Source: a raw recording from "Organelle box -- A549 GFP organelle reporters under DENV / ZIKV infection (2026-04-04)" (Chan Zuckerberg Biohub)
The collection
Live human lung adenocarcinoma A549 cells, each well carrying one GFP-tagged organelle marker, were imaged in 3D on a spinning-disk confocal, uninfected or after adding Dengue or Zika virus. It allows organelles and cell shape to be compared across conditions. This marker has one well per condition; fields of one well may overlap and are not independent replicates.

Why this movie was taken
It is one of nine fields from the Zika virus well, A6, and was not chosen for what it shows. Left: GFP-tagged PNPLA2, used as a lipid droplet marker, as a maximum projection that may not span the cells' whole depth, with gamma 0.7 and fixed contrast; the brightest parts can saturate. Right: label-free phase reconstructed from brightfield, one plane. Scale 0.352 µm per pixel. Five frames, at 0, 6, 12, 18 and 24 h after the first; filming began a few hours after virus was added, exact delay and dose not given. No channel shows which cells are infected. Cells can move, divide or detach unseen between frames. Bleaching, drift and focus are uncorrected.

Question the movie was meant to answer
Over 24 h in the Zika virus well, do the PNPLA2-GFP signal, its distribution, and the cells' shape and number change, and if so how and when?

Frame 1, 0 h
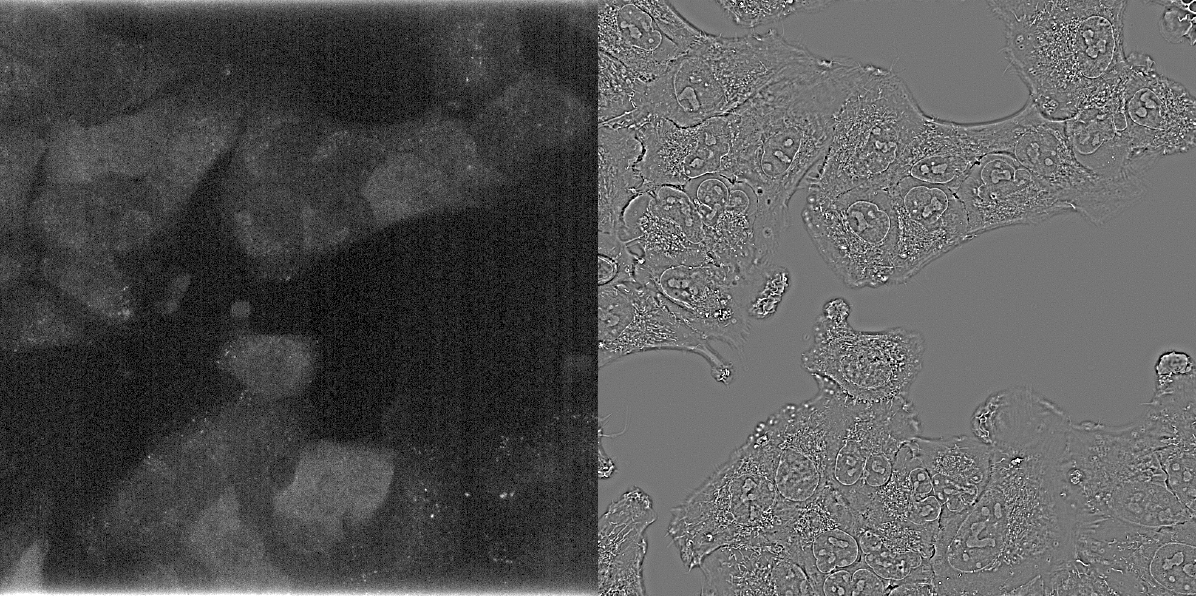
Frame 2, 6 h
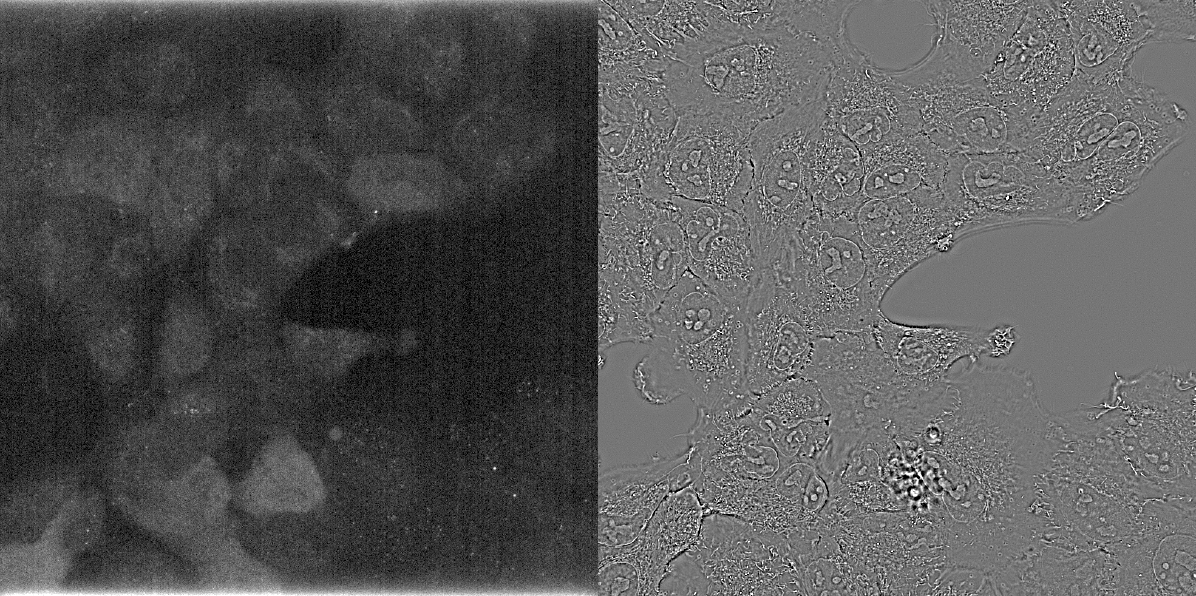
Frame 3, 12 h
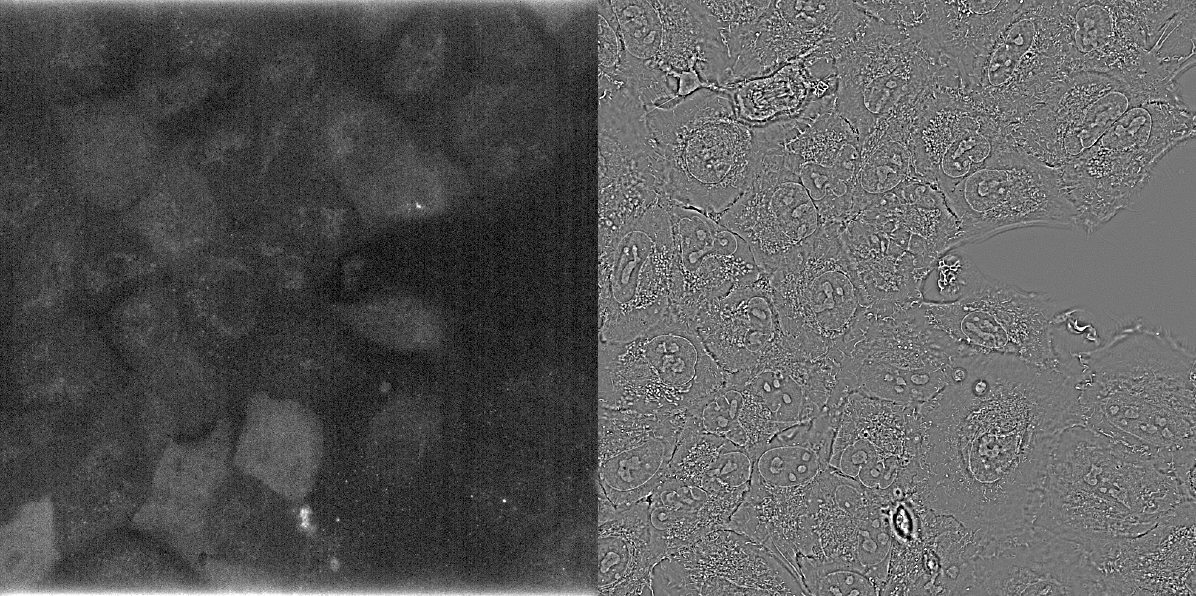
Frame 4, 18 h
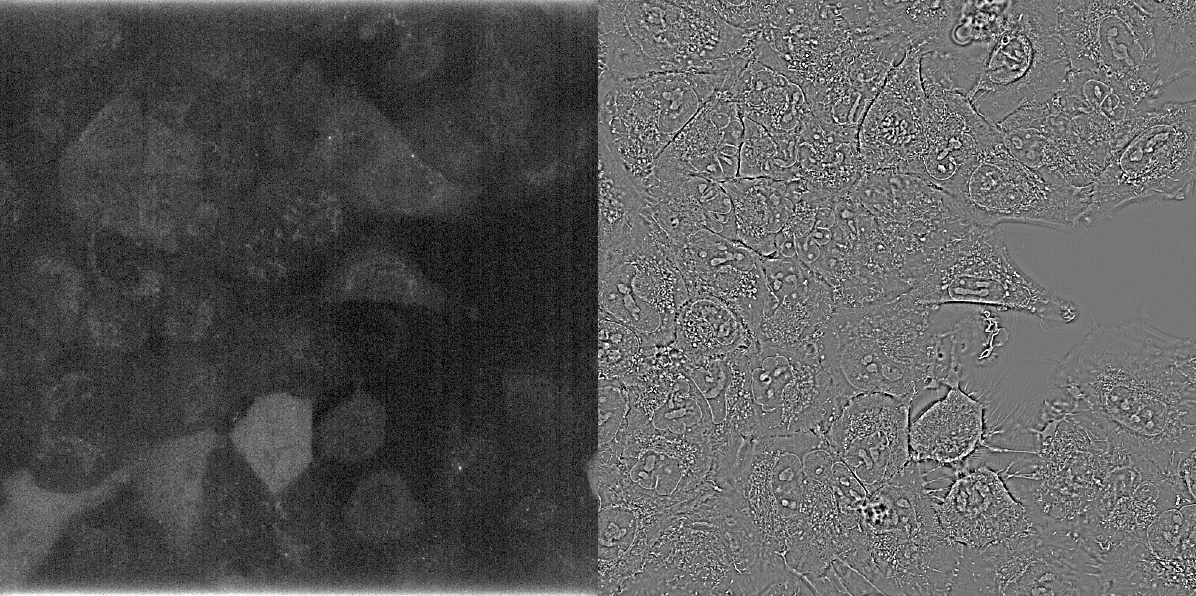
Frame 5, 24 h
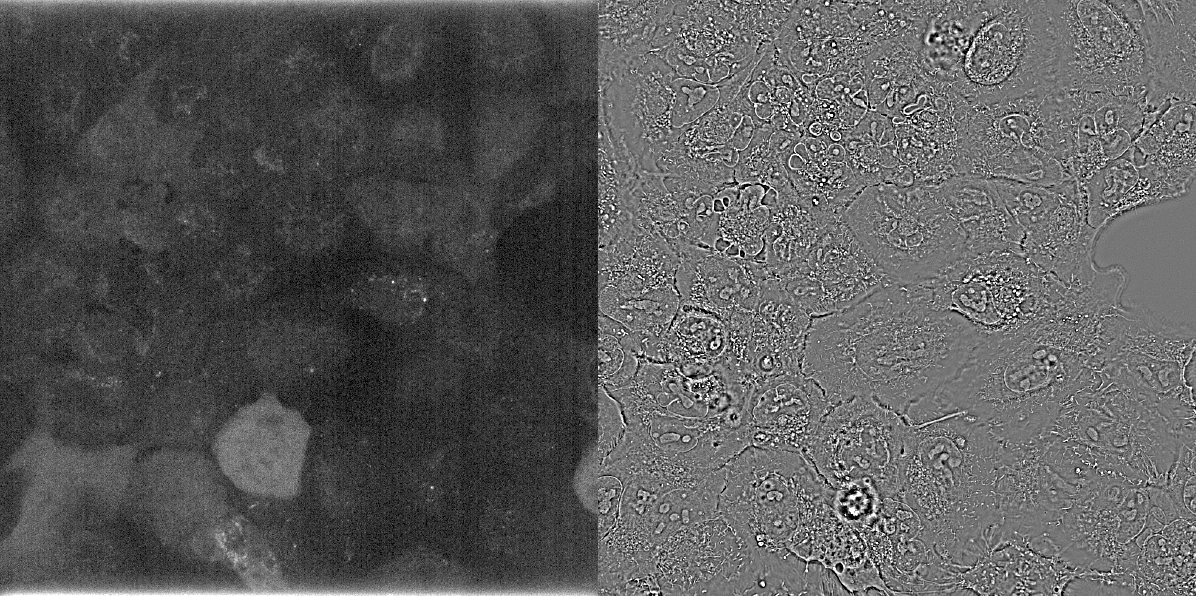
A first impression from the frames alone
Large rimmed vacuoles, mostly dark for PNPLA2, ring a cell late in the Zika well. Seen: at 24 h one cell has large, rimmed, clear compartments around a granular centre, and the PNPLA2 signal has dark holes there. At 18 h nearby cells only show coarser texture. The earlier comparison found similar cells in two other fields of this well and none in three uninfected fields. Known: Zika virus causes ER-derived vacuoles and paraptosis-like death in other cells [PMC6971992]. Inference: the vacuoles are fluid-filled, not lipase-coated droplets, and the cell entered this state within about six hours. Swollen endosomes or macropinosomes would look alike, and droplets lacking lipase are not fully excluded.

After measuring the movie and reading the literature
Foamy, vacuole-filled cells appear late in virus wells
At 24 h, each of the four virus-well fields opened (three Zika, one Dengue) held one cell ringed by large clear compartments that are dark for the lipase marker, and neither of two uninfected fields did; whether virus caused this was not tested.

What is missing matters most: no infection marker, one well per condition, no ER or endosome label, and no depth information. Viral cause, membrane origin and cell death are therefore untested.

What is seen is clear. At 24 h one cell in the upper sheet of this Zika field has a granular, lobed body ringed by smooth dark compartments with bright walls. In the previous frame the area holds ordinary cells. The segmented compartments are also holes in the PNPLA2 image, about 43 units below their surroundings and darker than all 500 shifted masks. Only three were segmented here, so the sizes are partial.

It repeats: four of four virus-well fields, three Zika and one Dengue, have one such obvious cell at 24 h and none earlier; two uninfected fields have none in ten frames. Across the four cells, 18 of 21 segmented lumens are darker than their own ring and three are not. Walls show no GFP enrichment. A detector ranked the four cells first among 30 frames, but it was tuned after they were seen, and an earlier version failed.

The Dengue case narrows the first reader's interpretation: this is not specific to Zika in this experiment. The best account is a rare late vacuolated state with aqueous contents, associated with virus exposure. Droplets are unlikely. The coarser texture noted at 18 h is no evidence, because phase contrast rises in uninfected fields too.

The main rival is that some compartments are gaps between cells. In the main movie several merge with cell borders, and a shrinking cell could leave such pockets. Most segmented lumens are fully walled in the plane, but segmentation favoured walled objects. The layered foam in ZIKV_5 is the best evidence for vacuoles.

Imaging could not easily invent them: phase is a single plane and GFP is a separate channel with matching holes. The projection can hide or dilute a hole, and cannot say whether a compartment is inside a cell. Six-hour gaps prevent tracking the same cell.

Zika-induced, ER-derived vacuoles are known in other cells (PMC6971992; PMC7508361; PMC9555206), and A549 cells make macropinosome-type vacuoles under a drug (PMC9267113). The primary Zika report could not be opened. What may be added is the rare A549 form in both virus wells. The archive's 3D phase stacks and its NCLN and LAMP1 wells could test closure and membrane identity (record); infection staining in replicate wells would test cause.

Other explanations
1. Gaps between cells (about 20%; higher for the main and DENV_7 cells): a shrinking cell leaves fluid pockets divided by strands. For: edge position and continuity with dark borders. Against: closed, layered foam in ZIKV_5. GFP does not decide: lumens (82-108) lie between cell-free areas (58-73) and surrounding cell (103-151).
2. Swollen endosomes or macropinosomes: compatible with every image; this rivals ER origin, not vacuolation. A549 cells make such vacuoles under a drug (PMC9267113).
3. True vacuolation unrelated to virus (rare death, plating, density or well effect; about 15%, overlapping the others). With 4/4 against 0/2 the exact probability is 1/15 even if fields were independent, which they are not.
4. Lipid droplets without lipase (<5%): lumens are dark in phase and packed as polygons; wall GFP is not raised. No neutral-lipid dye.
5. Focus or reconstruction artefact (<3%): local, with neighbours in focus and matching holes in the separate GFP channel. Halos from floating debris look different.

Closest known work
Nearest opened: PMC6971992 (passages), a review citing Monel et al. 2017 for extensive ER-derived vacuoles and paraptosis-like death in Zika-infected cells by time-lapse and electron microscopy. Same: massive vacuolation in a Zika setting. Differs: infection and ER origin are reported there and untested here. Left as possibly new: rare A549 cells, PNPLA2-dark lumens, and the same look in one Dengue field.
Monel et al. 2017 (PMC5470047): tried, not in the open collection, so whether it covers A549 or Dengue is unknown. PMC9555206 says it used HeLa, foreskin fibroblasts and astrocytes.
PMC7508361 (passages): Zika in human myoblasts, paraptosis-like vacuolation; other cell type.
PMC9555206 (passages): Zika vacuoles in neural progenitors by electron microscopy; other cell type.
PMC9267113 (passages): A549 vacuolation by jaspine B, attributed to methuosis; same cell line, no virus.
PMC8121593 (abstract only): Dengue exposure vacuolates monocytic phagocytes; other cells.
PMC6249643 (abstract only): label-free imaging of cytopathic effects of other viruses.

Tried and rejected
A first detector of rimmed dark spots failed: uninfected frames reached clusters of 10 and it gave the Dengue cell only 5. A stricter one recovered all four cells but was tuned afterwards. Comparing lumen GFP with cell-free background does not separate vacuoles from gaps. Wall GFP was tested for a lipase coat and showed no enrichment. Whole-frame phase contrast does not separate virus from control wells. One cell shared by overlapping Zika fields was rejected: shape, compartments and neighbours differ.

